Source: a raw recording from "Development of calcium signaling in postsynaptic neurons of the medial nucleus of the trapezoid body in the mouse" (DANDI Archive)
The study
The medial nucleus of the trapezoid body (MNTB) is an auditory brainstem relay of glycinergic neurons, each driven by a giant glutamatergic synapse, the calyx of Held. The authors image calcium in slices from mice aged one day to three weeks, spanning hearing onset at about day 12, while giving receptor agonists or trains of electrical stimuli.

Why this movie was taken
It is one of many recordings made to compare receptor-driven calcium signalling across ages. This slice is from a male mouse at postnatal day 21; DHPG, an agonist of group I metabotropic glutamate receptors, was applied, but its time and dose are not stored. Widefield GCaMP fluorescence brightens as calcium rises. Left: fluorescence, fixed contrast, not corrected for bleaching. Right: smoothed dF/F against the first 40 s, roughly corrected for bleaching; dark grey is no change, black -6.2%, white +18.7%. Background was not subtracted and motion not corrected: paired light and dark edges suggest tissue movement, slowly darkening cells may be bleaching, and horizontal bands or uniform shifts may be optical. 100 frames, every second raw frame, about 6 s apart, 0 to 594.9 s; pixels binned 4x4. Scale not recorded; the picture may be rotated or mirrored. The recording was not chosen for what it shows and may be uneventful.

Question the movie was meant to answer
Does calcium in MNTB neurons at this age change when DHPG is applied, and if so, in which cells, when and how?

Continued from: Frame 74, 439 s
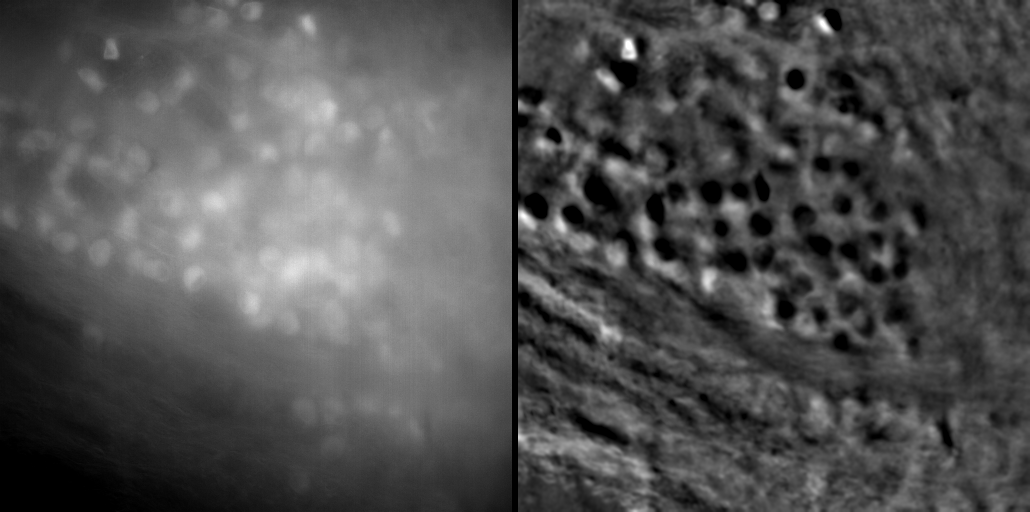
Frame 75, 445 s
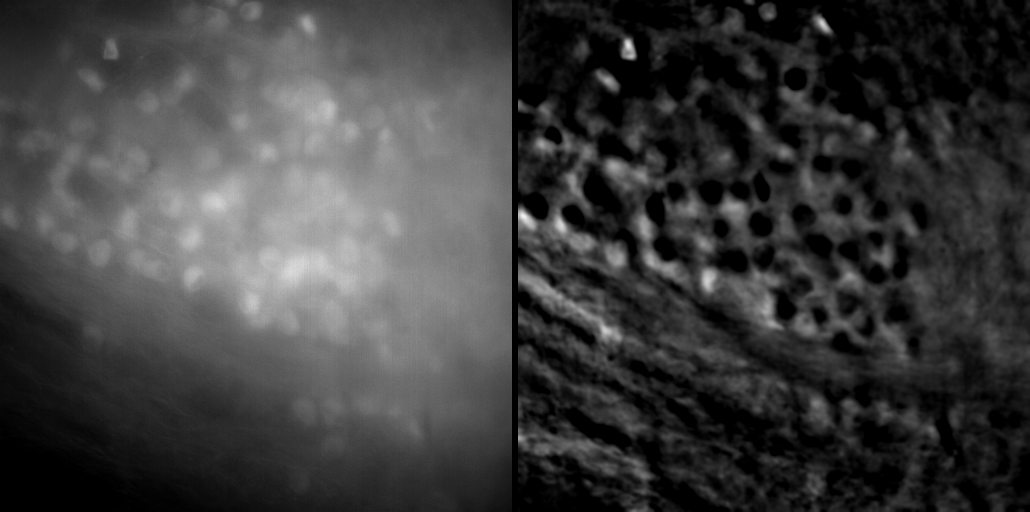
The MNTB neurons show no calcium rise between 439 and 445 s. dF/F falls within one 6 s step, and two changes are superimposed. Straight bands along opposite edges of the field darken most, taking in outlying neurons and outer tract fibres together, as at 276 and 337 s. The strip between them also falls, by somewhat more than 1% in clustered somata, the tissue between them and the nearer tract, continuing the easing seen at 439 s. The bands follow position in the image rather than cell type, and those before reversed quickly; one frame cannot yet show whether either fall will. Signalling through mGluR1 or mGluR5 should not obey such borders, and a shared fall in neurons and myelinated fibres again points to illumination.

The somata keep their outlines and almost their positions, so the slice has not lurched. Some outlying cells seem to lose their dark partners only because the surrounding tissue has sunk to the display floor. That floor also hides any further fall in the darkest somata, but a large rise would still show, and none does. The tract-facing patch dims with its neighbours.

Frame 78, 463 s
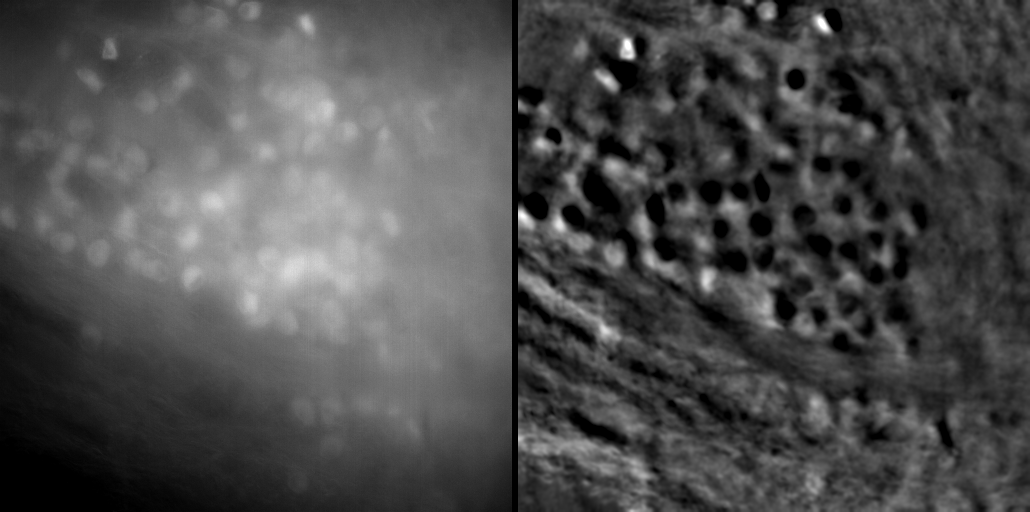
The MNTB neurons still show no calcium response to DHPG between 445 and 463 s: no soma brightens on its own, and the darkened cells in the cluster keep their outlines and low signal throughout. The dark bands of 445 s are gone by 451 s, in outer cells and outer tract fibres together, which confirms another brief optical or camera effect. The fall between them does not reverse with them: the middle of the cluster stays low to 457 s and regains only a little by 463 s. From 433 to about 454 s somata lost about 5%, no more than the tissue between them or the tract, so this again looks like one of the slower shared changes in light rather than calcium handling in the principal neurons.

Bright outlying cells regain their dark partners as the surrounding tissue lifts off the display floor. The whole slice meanwhile slides forward by several hundredths of a soma's width, mostly by 457 s, carrying somata and fibres together. The tract-facing patch again shows no onset of its own.

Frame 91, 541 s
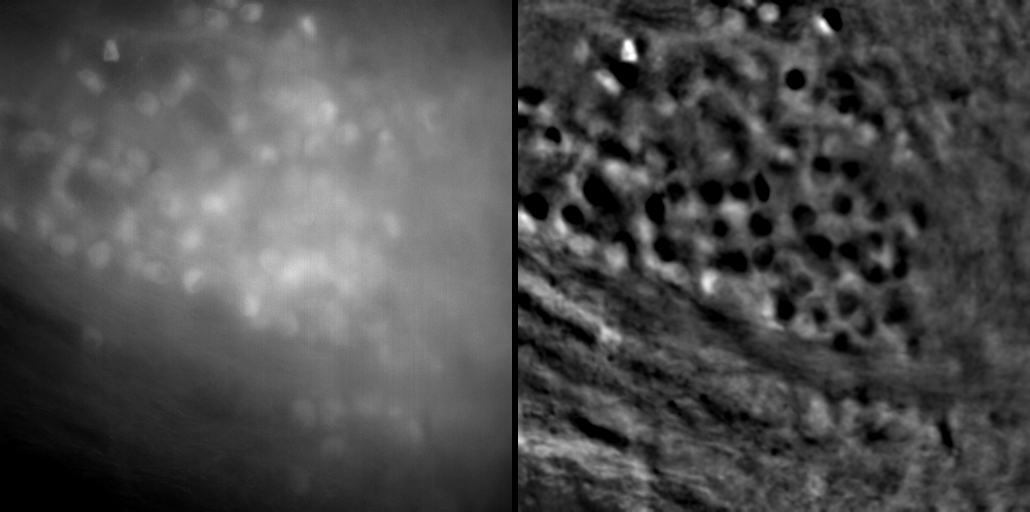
The MNTB neurons still show no recognisable calcium response to DHPG between 463 and 541 s: no soma brightens abruptly, oscillates or recruits its neighbours, and the darkened cells keep nearly the same outlines and low signal. At 475 s the straight bands along the field's edges darken while the middle of the cluster changes little. The loss is gone by 481 s, so this is another brief optical or camera effect rather than calcium handling in the principal neurons.

From 481 to 535 s dF/F climbs slowly across the field, by almost 2% through the cluster, and bright somata gain no more than the tissue between them. At 541 s much of that is lost in one step, by about 3% of the fluorescence in somata, the tissue between them and the tract alike, as the slice shifts slightly. Both changes fit shared light or mechanics better than receptor signalling. Several outlying cells look crisper while others soften, which fits a changing focus. The tract-facing patch still has no onset of its own and seems, if anything, slightly less bright.

This makes a large, sustained rise through mGluR1 or mGluR5 unlikely over the interval. Weak coupling at P21 is one possible reason, but the unknown application time and the displaced somata prevent a firm conclusion.

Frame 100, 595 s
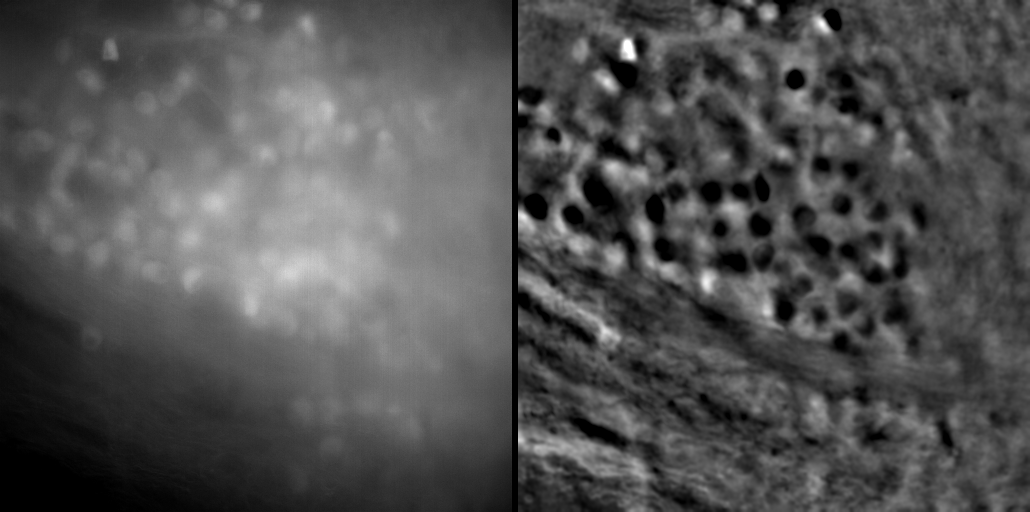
The MNTB neurons finish the recording without a recognisable calcium response to DHPG: from 541 to 595 s no soma brightens abruptly, oscillates or recruits its neighbours, and the darkened cells keep their outlines and low signal. The shared fall that began at 541 s reaches its lowest point at 559 s, then lifts by about 1.5% through the cluster to 595 s, with bright somata gaining no more than the tissue between them. At 577 and 589 s bands along the field's edges darken for one frame each and recover by the next, sparing the strip between. Both fit the earlier optical changes, not signalling in receptor-bearing neurons. The isolated cell within the tract shows a clear rim around a dim centre, probably cytoplasmic GCaMP around its nucleus.

Over the whole movie, a large, sustained rise shared by these P21 neurons is not seen. Weak mGluR1 or mGluR5 coupling to calcium after hearing onset could explain that, but so could a low dose, poor delivery or late application. Small or brief responses, especially in displaced cells, remain untested. The cluster loses sharpness while outlying cells far from the tract gain it, and all the tissue fades, so the lasting darkening should not be read as a DHPG-induced fall in calcium.

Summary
MNTB principal neurons normally turn calyx of Held input into precisely timed glycinergic inhibition. DHPG bypasses that fast synapse: mGluR1 and mGluR5 typically act through Gq and IP3 to release stored calcium, sometimes with added calcium entry.

Here the neurons stayed near baseline at 0 to 30 s, partly by construction. The slice crept throughout, fastest before about 210 s and to about half a soma's width by 595 s, giving somata and myelinated fibres paired edges together. Clustered somata blurred and darkened as they left their baseline position or focus, while outlying cells far from the tract sharpened, and all the tissue faded.

Slower changes were shared. Signal fell at 216 to 228, 349 to 391, 439 to 451 and 541 to 559 s, and partly recovered between. Somata changed by no larger a fraction than the tissue between them, and several falls came as the slice slipped back along its drift. Briefer losses, as at 132, 276, 337, 475, 577 and 589 s, were straight bands along the field's edges that crossed bright and dim tissue alike. Both kinds favour optics or mechanics over calcium handling. No clustered soma showed a recognisable transient, plateau, oscillation or spread to neighbours.

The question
The movie answers only partly. I saw no DHPG-like calcium rise in any identifiable MNTB neuron, so there is no responding cell or onset to report. A soma-specific rise of a few percent lasting a minute should have stood out in most clustered cells. A weak diffuse rise is harder to exclude: the shared lifts at 318 to 330 s and 397 to 433 s were not led by somata, but light changes could hide or mimic a small response. In another P21 slice given DHPG, diffuse brightening lasted from about 140 to 250 s and was proportionally strongest in the dim margin; its source is unclear, and this slice showed nothing like it then.

The patch at the tract-facing border brightened with the drift. The cell that brightened most, an outlying one far from the tract, rose in step with the slice's displacement and became crisper, so focus is the likelier cause for both. Weak receptor coupling at P21 is possible, but unknown dose and timing, displaced somata and 6 s sampling leave weak, brief or masked responses untested. The darkening is not evidence of a calcium fall.

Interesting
First, resting GCaMP differs widely between somata at 0 s, and some cells look filled while others show a rim around a dim centre (one in the cluster at 210 s). Expression, nuclear entry of the indicator, cell health or focus could explain this. The difference is clear, its cause uncertain. Confocal stacks with a nuclear dye and a calcium-independent marker would test it.

Second, an isolated labelled cell sits within the fibre tract (emerging from about 340 s, clearest at 595 s), and a small group lies on the tract's far side (210 s onward). They could be displaced principal neurons, neighbouring-nucleus neurons or glia. I am confident they are labelled cells, not of their identity; glycinergic, calyx and glial markers would help.

Third, cells beside the tract moved further than those at the cluster's opposite end, and the cluster lost focus as far outlying cells gained it. Tilt would explain both; uneven swelling or relaxation, perhaps constrained by myelinated fibres, could add to it. The unevenness is fairly clear, the mechanism a guess. Registered z-stacks with vehicle and osmolarity controls would distinguish them.

